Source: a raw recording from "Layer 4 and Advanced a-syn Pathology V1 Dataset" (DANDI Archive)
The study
Alpha-synuclein preformed fibrils, which seed Lewy-like aggregates, were injected into mouse primary visual cortex (V1). Neuronal calcium was then imaged in vivo, in layer 4 (3-6 months after injection) and at an advanced stage (11-13 months).

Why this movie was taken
It is one of many recordings in the advanced-stage set, not chosen for what it shows. Live Thy1-jRGECO1a mouse 1258, V1, 12 months after injection; the file does not say whether it received fibrils or was a control. Two-photon imaging of jRGECO1a, a red calcium indicator in excitatory neurons that brightens when they fire and does not label aggregates. The run is labelled DG, read as drifting gratings; stimulus times are not stored. Left: fluorescence, fixed contrast. Right: dF/F against each pixel's 30th percentile, black 0% to white +36%; fine speckle is noise, embossed edges are tissue motion. Raw rate 10 Hz; four frames averaged, so 0.4 s per frame, 150 frames, 0-59.6 s, an excerpt (raw frames 551-1150 of 1500). Rigidly aligned and smoothed in time and space, which blurs brief events. Bleaching not corrected. Spatial scale not recorded; the view may be rotated or mirrored.

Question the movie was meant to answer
What calcium activity do V1 excitatory neurons show during a visual stimulation run at this late stage, where and when?

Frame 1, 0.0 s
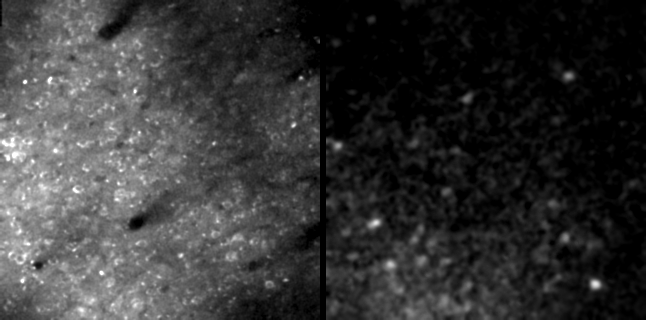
This is the visual cortex of a living mouse. Excitatory neurons lie in a felt of their own dendrites and axons, the neuropil, which blood vessels cross as dark, unlabelled gaps. Many cell bodies appear as rings because jRGECO1a carries a nuclear export signal, so it fills the cytoplasm and largely spares the nucleus. The few solid, very bright bodies may be cells with high calcium or indicator trapped in lysosomes, which happens in Thy1-jRGECO1a lines (PMC6181368), or in a mouse this old, autofluorescent lipofuscin; brightness alone doesn't mean firing.

When a V1 neuron spikes, voltage-gated channels admit calcium, the indicator brightens within tens of milliseconds, then fades as calcium is cleared: in these lines it lost half its signal in about 0.11-0.18 s after a grating response (PMC6181368). A cell that stays bright for a second or more is therefore probably still spiking. In healthy V1, gratings drive cells tuned to their orientation and direction, so each stimulus normally recruits only a subset. The run probes whether such activity persists at 12 months; it cannot show aggregates, and this animal's treatment is unknown.

At the start the network is sparsely active: about half a dozen scattered, soma-sized spots stand clearly above baseline, while most visible cell bodies do not. A weak, diffuse elevation across one side of the field, around several of these cells, probably reflects neuropil activity, though slow baseline drift could contribute. Whether a grating is on is unknown.

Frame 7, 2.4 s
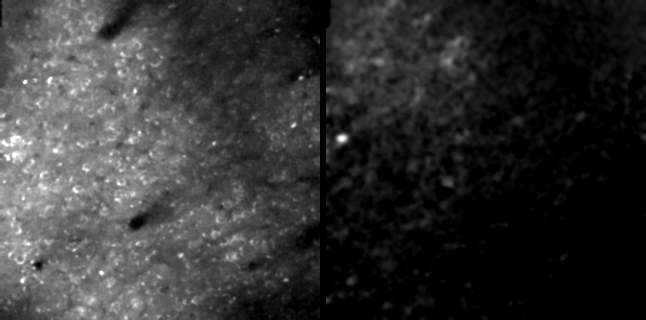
The active set of neurons turns over within about two seconds. The ring-shaped cell that was brightest at the start fades between 0.4 and 1.2 s, and its ring nearly disappears into the neuropil. A second cell, across the field, stays up until 0.8 s and is gone by 1.6 s. This staggered decay is what calcium extrusion after separate spike bursts would produce. By 1.6 s a neuron at the edge of the bright cluster has switched on; it peaks around 2.0 s and is still high at 2.4 s, so it was probably firing repeatedly.

The diffuse elevation strengthens until about 0.8 s, then collapses by 2.0 s, too fast for the slow drift I suggested earlier. It probably reflects summed activity in dendrites and axons. At 2.4 s a new diffuse rise, about 5%, appears on the opposite side, around the upper vessel. The cell rings there stay sharp and in place to within a small fraction of a cell body, so neuropil calcium explains it better than tissue moving sideways or out of focus, though a very small focus change cannot be excluded. Without stimulus times, none of this can be tied to a grating.

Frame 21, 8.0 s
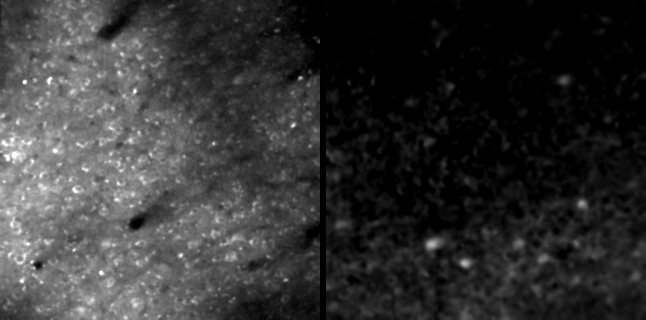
Individual neurons keep firing in turn while the diffuse signal passes through a rise and a field-wide dip. The one-sided rise peaks at 2.8 s, about 12% above its usual level around the cluster and upper vessel, as the far corner is already sinking. By 3.6 s it has collapsed and the far side is some 11-14% down; the field recovers over roughly 2-3 s. The elongated patches within the rise lie over cell bodies that brighten together, and the tissue's fine structure stays sharp and in place. That favours joint activity of those neurons and their neuropil over movement through focus.

The cluster neuron that was high at 2.4 s is nearly dark by 3.2 s, when another soma deeper in the field is briefly bright. A different neuron near that same edge comes up at 4.4 s, is above the dF/F ceiling from 4.8 to 6.4 s, and is still about 15% above baseline at 7.2 s. As jRGECO1a fades within a fraction of a second, that is sustained firing. At 6.0 s several more widely spaced cells are active, two of them strongly; by 7.2 s those two have faded and others have replaced them.

At 5.2 s somata are bright against a quiet background, so local firing doesn't require a field-wide rise. At 8.0 s a weak elevation covers the far side, around several active cells.

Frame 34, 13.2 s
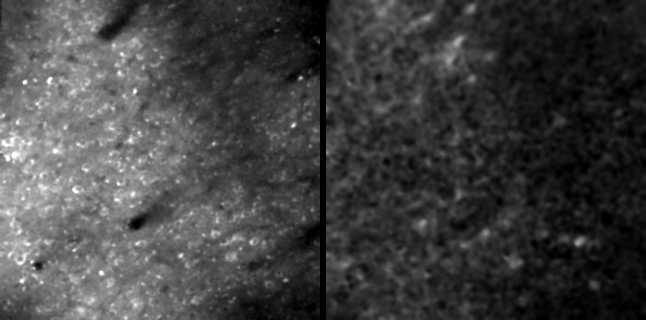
One neuron now gives the strongest response so far, while the set of active cells keeps turning over around it. Beyond the central vessel, this soma is moderately up at 9.6 s and above the dF/F ceiling from 10.0 to 11.2 s. At its brightest, about 80% above baseline, its ring stands out in the raw fluorescence; it is near baseline by about 12.4 s. That fits a strong, sustained spike burst followed by calcium clearance. A group near one edge peaks at about 11.2 s, overlapping it, so firing is partly shared and partly staggered. The cluster-edge neuron is bright again at 10.0 s, eight seconds after its first response, and another neuron is bright at 8.8 s and up again at 12.4 and 13.2 s: individual cells can be re-recruited, perhaps by a repeated grating, perhaps spontaneously.

The tissue moves most between about 10.8 and 12.4 s, which makes weak spots there uncertain. By 13.2 s it has steadied, few somata stand out, and a diffuse rise covers the cluster side. Its brightest streaks lie beside a vessel, over cell bodies, so neuropil and somatic calcium probably contribute, though vessel change remains possible.

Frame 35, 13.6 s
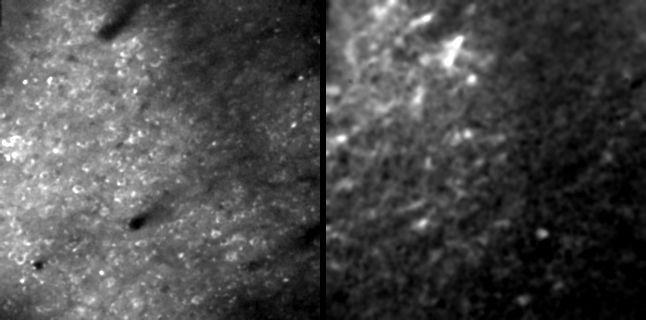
Neuropil and a set of neurons on one side of the cortex brighten together within 0.4 s, about 15% above their usual level, while the far side sinks back toward baseline. A slight tilt through focus could raise one side and lower the other, but cells would then dim as often as brighten and their outlines would change. Here the rings stay sharp and in place, and the compact changes are mostly increases. Shared input that has reached one part of the field as activity fades in another fits better, though a small focus change cannot be excluded.

The strongest signal, two faint patches at 13.2 s that now join into a bar just beyond the upper vessel's end, is a row of ring-shaped cell bodies with bright neuropil between them, so probably neighbouring active cells.

Other compact, soma-sized spots are also good candidates for firing neurons. One near the bar strengthens from a faint start, and another appears well away on the darkening side, where a general brightening can't explain it. Meanwhile the brightest cell there at 13.2 s disappears, which is quick but within jRGECO1a's decay once spiking stops.

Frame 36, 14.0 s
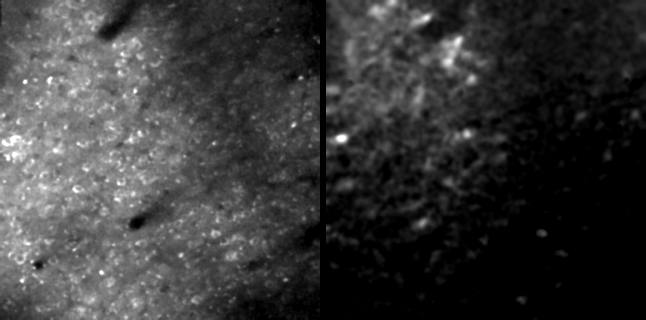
The cortex dims broadly, yet one neuron holds its signal, so its calcium is probably its own firing. This cell, at the edge of the bright cluster, is bright at 13.6 s and stays about 27% above baseline at 14.0 s while the tissue around it darkens, making it the strongest compact signal; a shared brightness change can't explain that. The cluster's high resting fluorescence evidently doesn't prevent a calcium response there.

The dimming advances from the dark far side toward the cluster and upper vessel, and much of the far side is now below baseline. The cell rings remain sharp and in place, so calcium falling in neuropil fits this sweep better than a focus shift; changing blood absorption could add to it.

Against that falling background, the isolated cell on the darker side weakens, so its spiking has not necessarily stopped. The bar beyond the vessel fades but still holds compact bright spots at both ends, as separate cell bodies would. A neuron nearer the centre of the field stays clearly visible, suggesting calcium that is still elevated.

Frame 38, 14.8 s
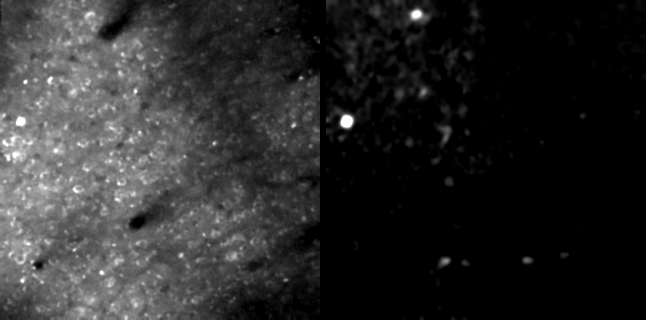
A second neuron beside the bright cluster takes over as the dominant active cell, rising so strongly that its calcium probably reflects a sustained spike burst. Barely distinguishable at 14.0 s, it exceeds the dF/F ceiling by 14.4 s and by 14.8 s appears as a solid body in the raw fluorescence. The cluster-edge cell is still up at 14.4 s and near baseline by 14.8 s; seeing both at once argues against one cell shifting. A soma near the top edge also passes the ceiling, its ring now clear in the raw image.

These cells brighten while the diffuse signal collapses across most of the cortex, again separating local firing from whatever drives the field-wide changes. The cell bodies of the bar fade with that background, as jRGECO1a's quick decay predicts if they stop firing together, though the overall dimming also hides them. Several weak spots share nearly one scan row, so brief motion could mimic activity there.

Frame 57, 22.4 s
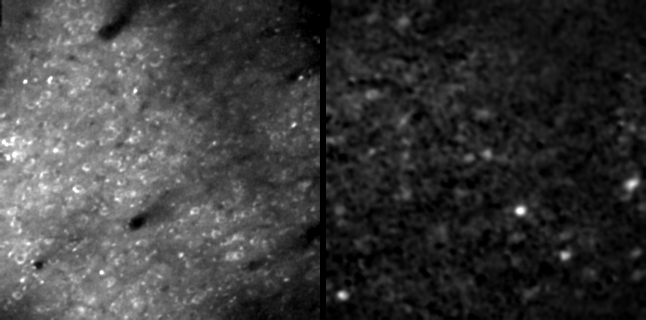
Activity keeps passing between scattered neurons, and some of the same cells come back. The neuron beside the bright cluster stays above the dF/F ceiling until 16.4 s, although its body is already dimmer in the raw fluorescence, and is low by 17.2 s: a prolonged spike burst followed by calcium clearance. The cluster-edge cell then exceeds the ceiling from 17.6 to 18.0 s. It has now peaked near 2.0, 10.0, 14.0 and 18.0 s, intervals that are all multiples of 4 s, which spontaneous firing would rarely produce; a regularly repeating stimulus probably drives it. The soma near the top edge fades by 16.0 s, is bright again from 17.2 to 18.4 s, then goes quiet.

Two of the weak same-row spots I suspected of being motion at 14.8 s now look like real neurons: one is up in the same place at 16.8-17.2 s, the other at 18.4 s and again at 22.4 s. A neuron near the lower corner is also up at 18.4 and 22.4 s, dark at 20.0 s between, and a third, at the far edge, goes from weak to strong. The soma beyond the central vessel fires again at 22.4 s, about 12 s after its first burst. These 4 s and 12 s spacings strengthen the case for shared, timed input.

The field-wide dip recovers by 17.2 s, first on the far side, so it was transient, not bleaching.

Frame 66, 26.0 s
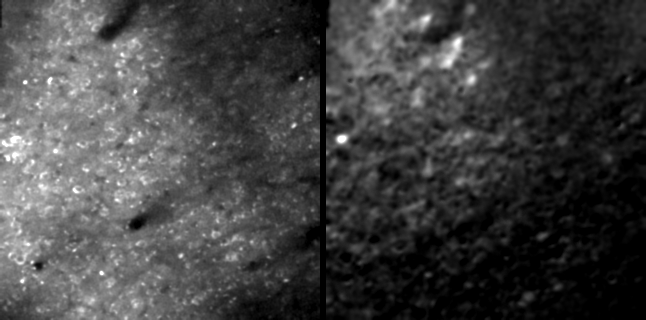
The population hands activity on once more, then narrows to one strongly active neuron. The four cells that stood out at 22.4 s fade by 23.6 s, while others take over: a soma beyond the upper vessel, one at the top edge and one in the lower corner stay up until 24.0 s. Two more somata peak at about 24.8 s. The tissue moves during these responses, so their onsets are approximate. By 25.6 s nearly all are quiet, but the neuron at the edge of the bright cluster has passed the dF/F ceiling and holds there at 26.0 s, eight seconds after its last strong response and so again on its 4 s schedule.

Between 25.6 and 26.0 s the cluster side brightens as the other sinks below baseline, and the bar beyond the upper vessel's end appears, much as at 13.6 s and, more briefly, at 2.8 s. The same separate spots return each time: the bar's cell bodies, one beside them and others nearer the cluster. The larger tissue movement two seconds earlier did not light them. This repeated set favours a group of neurons and their neuropil recruited together, perhaps by one particular grating, over a recurring tilt.

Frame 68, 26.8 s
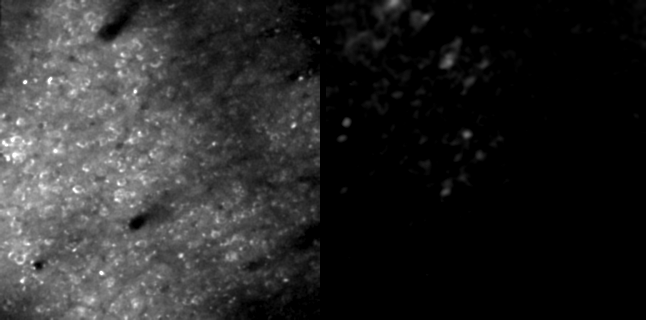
The cortex dims almost everywhere, yet several neurons still rise above their surroundings, so local spiking probably continues. One neuron near the centre of the field is up at 26.0 s, brightens at 26.4 s and remains among the strongest signals at 26.8 s. The dominant cluster-edge neuron fades over both steps, through calcium clearance plus the shared dimming, while a separate soma beside it, the one that led at 14.8 s, emerges from below-baseline surroundings at 26.8 s. That looks like one cell handing over to another, in the same order as before.

The dimming starts on the already dark side and spreads across the tissue within 0.8 s, repeating the sequence of 13.6-14.8 s: a one-sided rise, then a wide collapse. Cell rings stay sharp and in place, so the tissue has not left focus; a fall in neuropil calcium sweeping across the field fits best. On the dark side cell contrast also drops, as extra blood absorption would cause; in other V1 recordings gratings dimmed even a calcium-insensitive label this way (PMC12119086). The bar's cells fade too, though those at its lower end persist. Weakly active cells may be hidden below baseline, so this apparent quiet does not show that the network stopped firing.

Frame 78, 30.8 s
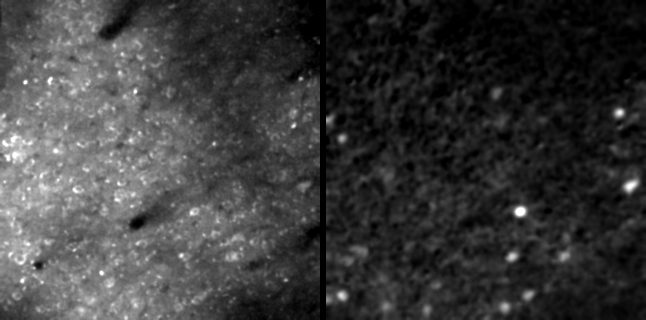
Firing passes through at least three sets of neurons while the cortex recovers from its dip. The soma that was emerging beside the bright cluster exceeds the dF/F ceiling from 27.2 to 28.4 s, appearing as a solid body in the raw fluorescence, is up again at 29.2 s, then fades, consistent with strong bursts followed by calcium clearance. Because it peaks while most tissue is still below baseline, the dip did not silence the network. By 29.6-30.0 s the cluster-edge cell takes over, 4 s after its last peak, alongside an edge cell, one above the central vessel and one in the lower field. All four weaken by 30.8 s, as the soma beyond the central vessel becomes brightest from 30.4 s with others toward the far and lower edges.

Background recovery over roughly 2-3 s again rules out bleaching. It comes first to the far side, by about 28.4 s, and to the cluster side by 29.2 s, the same order in which they dimmed. A lull in neuropil activity passing across the field fits this order, and clearing of extra blood volume could add to it. Recovery may reveal weak cells, though not explain such strong, local rises.

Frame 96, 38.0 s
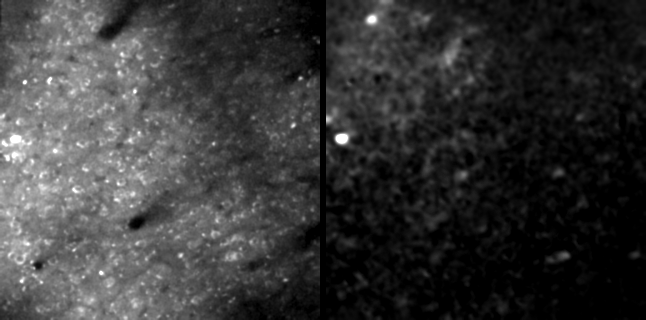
Several neurons respond again in the same places within seconds, which looks like recurring input rather than random turnover. The soma beyond the central vessel, brightest at 30.8 s, is mostly gone by 32.0 s and up again at 34.4-35.2 s. A lower-field neuron active at 30.8 and 32.0 s returns at 35.2 to 36.8 s. A top-edge cell is bright at 34.4 s, fades, and is bright again at 38.0 s. The cluster-edge neuron is up at 34.0 s, quiet at 36.8 s and above the dF/F ceiling at 38.0 s. Its peaks now fall at 26, 30, 34 and 38 s, one every 4 s, so a stimulus cycle of that length, with each cell answering only some cycles, is the likely driver.

The upper cortex, below baseline at 36.8 s, has risen while the lower side has sunk, and the bar of cells beyond the upper vessel is coming back. This pairing has now appeared at about 2.8, 13.6, 26.0 and 38.0 s, each time with a response at the cluster edge at or just before it. The spacings, near three 4 s cycles, suggest that a particular stimulus recruits this group of neurons and their neuropil; without stimulus times that remains an inference.

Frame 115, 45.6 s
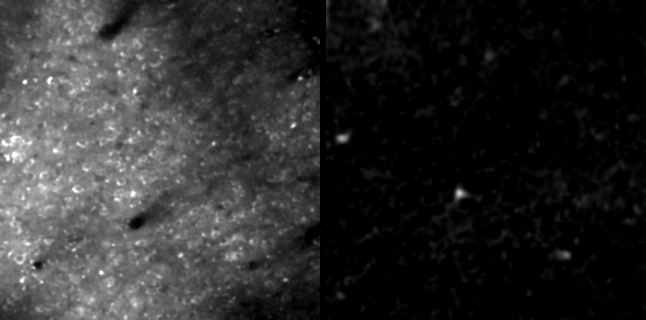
The cortex goes through its fourth collapse straight after a one-sided rise, while firing continues in scattered neurons. The rise peaks at 38.4 s; by 39.2 s nearly the whole field is below baseline, yet the cluster-edge neuron is still moderately elevated, so it probably fired until shortly before. The bar beyond the upper vessel has shrunk to a compact, soma-sized spot, which fits one of its cell bodies staying active longest.

The diffuse signal recovers by about 42.4 s, then slips slightly by 45.6 s, far less than in the collapses.

Meanwhile different somata lead at 40.0, 41.6, 43.6 and 44.0 s. The top-edge cell is bright at 40.8 s, weaker at 41.6-42.0 s and bright again at 43.2-43.6 s. The cluster-edge cell responds at about 42.0 s and is rising again at 45.6 s, keeping its 4 s spacing even when no field-wide rise occurs, so its timing does not depend on the slow cycle. At 45.6 s a neuron above the central vessel dominates, its body bright in raw fluorescence.

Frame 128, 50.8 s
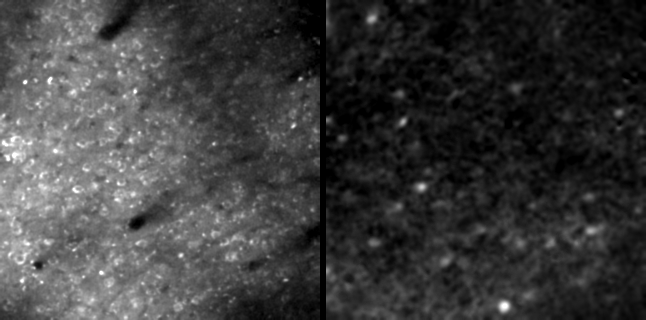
Excitatory neurons resume firing as the cortex emerges from another field-wide dip. The cluster side rises sharply by 46.4 s, with the bar of cells beyond the upper vessel and the same companion spots as before; all collapse by 47.2 s, and nearly everything is below baseline at 48.0 s. The signal recovers over roughly 2 s, again first on the far side, so bleaching is not the cause. This rise comes 8 s after the one at 38.4 s, so the regular 12 s cycle I suggested doesn't hold; both intervals are close to whole numbers of 4 s cycles, as expected if a particular stimulus recurs in a variable order.

The cluster-edge neuron, still strong at 46.4 s and lost in the dip, reappears moderately at 49.2 s, exceeds the dF/F ceiling from 49.6 to 50.4 s, and is weak by 50.8 s: a second strong burst 4 s after the first. A soma further into the field rises and falls with it, bright in raw fluorescence too, as does one at the top edge, perhaps through shared input. By 50.8 s a lower-edge neuron leads, with weaker scattered cells, so strong responses aren't confined to the cluster.

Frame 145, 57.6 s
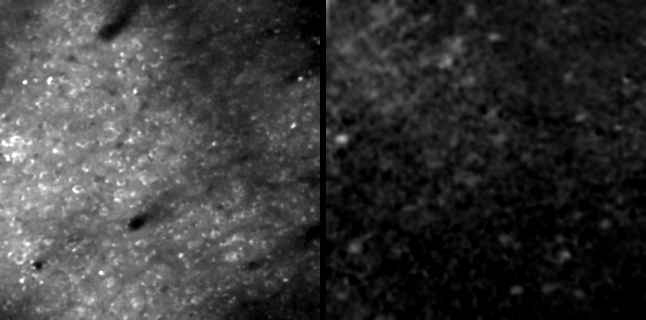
Different neurons take the lead every second or two, and four fire nearly together before going quiet. The lower-edge cell is back near baseline by 52.0 s, when a neuron in the dim upper part of the far side reaches the dF/F ceiling, where it stays until 52.4 s; it is still visible at 53.2 s. From about 52 to 55.2 s the tissue moves, so weaker spots are uncertain, but the cluster-edge soma clearly peaks at 54.0 s, 4 s after its last burst.

At 56.4 s, a pair above the cluster and another at the top edge are bright, one of each pair solid in raw fluorescence. Three have essentially faded by 57.6 s and one is faint, although the tissue around them has brightened, so calcium clearance explains this better than shared dimming. Their near-synchrony, within about 0.8 s, suggests common input, possibly a grating. The cluster-edge neuron responds again, on its 4 s beat.

The one-sided rise and the bar of cells beyond the upper vessel begin to return, about 11 s after the last, reversing the 52.0 s gradient. The movement between has not brought them out, while the same cells light up now with the tissue steadier, which favours recurring recruitment of this group over tilt.

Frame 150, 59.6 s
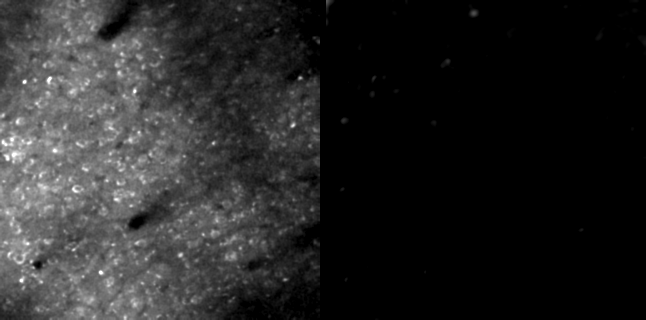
The cortex ends this excerpt in another field-wide dip, with a few neurons still rising above it. The one-sided rise peaks at 58.0 s, the sixth of its kind, then gives way from the already dark side at 58.4 s, and nearly all tissue is below baseline from 58.8 s. Cell rings remain sharp in raw fluorescence, so focus is not lost. The vessels darken by 59.6 s too, but only about in proportion to the tissue around them, so they give no separate sign of extra blood; falling neuropil calcium fits, with some blood absorption possible.

The cluster-edge neuron peaks with the rise, 4 s after its last burst, and vanishes by 58.8 s, its calcium clearance inseparable from the dip. A neuron deeper in the field strengthens at 58.4 s, against falling surroundings, and is lost by 59.2 s. A different soma near the cluster then emerges weakly, as a top-edge cell grows through 59.6 s, probably from fresh spiking. The bar again shrinks to a compact, fading spot, most likely one of its cell bodies.

Sparse, recurring activity therefore persists to the end, much of it on a 4 s beat that points to the gratings; its link to pathology stays open.

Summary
V1 excitatory neurons brighten when spiking admits calcium to their jRGECO1a-filled cytoplasm, then dim as calcium is cleared. From 0 to 59.6 s, firing stayed sparse and kept moving between scattered cells, most of them bright for about one to two seconds. Much of it followed a 4 s beat. A neuron at the edge of the bright cluster peaked near 2, 10, 14, 18, 26 and 30 s and then every 4 s to 58 s, and 37 of 135 responsive sites across the field showed unusually strong 4 s rhythm where about one was expected by chance. Other cells answered only some cycles: the soma beyond the central vessel fired at about 10.8, 22.4, 30.8 and 34.8 s. Four cells were active nearly together at 56.4 s, suggesting shared input.

A slower, field-wide signal ran alongside. The cluster side rose while the other sank, then nearly everything dipped, with peaks at about 2.8, 13.6, 26.0, 38.4, 46.4 and 58.0 s. Each rise lit the same cell bodies, including the row beside the upper vessel, while cell outlines stayed sharp and in place. Larger tissue movements at other times did not light them. Joint activity of a group of neurons and their neuropil therefore fits better than the tissue tilt I favoured in places, though a small focus change and blood absorption may contribute, especially to the dips on the dim side. Several somata brightened against the dips, so local firing continued. The earlier dips recovered, which rules out bleaching as their cause.

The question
The movie answers this largely. At 12 months, this V1 retains sparse somatic calcium activity, spread across the field, with strong, repeated responses at and beside the bright cluster and timing that is probably stimulus-driven. The 4 s rhythm also appears in another DG run from this mouse and in one from a different mouse, but not in this mouse's spontaneous run, so it very likely reflects the stimulus cycle. The frames at 26.0 and 38.0 s show the recurring cluster response best; those at 13.6 and 58.0 s show the field-wide rise, and at 59.6 s weak cells may be hidden below baseline. The movie cannot show which grating drove which response, what the cells were tuned to, or whether pathology changed them: stimulus identity and treatment are unknown and no aggregates are visible.

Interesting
1. Different cells follow the 4 s beat at different phases: most rhythmic sites peak near 2-3 s into each cycle counted from the start of the clip, and a smaller group near 0-0.8 s. They could be onset and offset responders. I am confident of the rhythm, unsure of this reading. Recorded stimulus times, compared between fibril-injected and control mice, would test it.

2. The one-sided rises recur after 8-12 s, close to whole numbers of 4 s cycles, so one grating direction may recruit this group. Neuropil responds reliably to gratings in other V1 recordings (PMC5519560), and gratings can also dim tissue through blood vessels (PMC12119086). I am fairly confident that the rise is neuronal, less so about the dip. Stimulus identity, running and pupil records and a calcium-insensitive second fluorophore would separate these.

3. Some compact bodies, such as the pair in the upper part of the cluster side, stay bright in every frame without a clear dF/F response; their raw display is saturated, so only dF/F could reveal a change. They may hold lysosomal indicator or lipofuscin, or be neurons with high resting calcium; a high baseline would also mask small responses. My confidence is low. Spectral or lifetime imaging and matched histology for lipofuscin, lysosomes and phosphorylated alpha-synuclein would distinguish these. In another fibril model, somatosensory neurons were more active and more synchronous at nine months (PMC8643497); whether that applies here cannot be judged without knowing this animal's treatment.

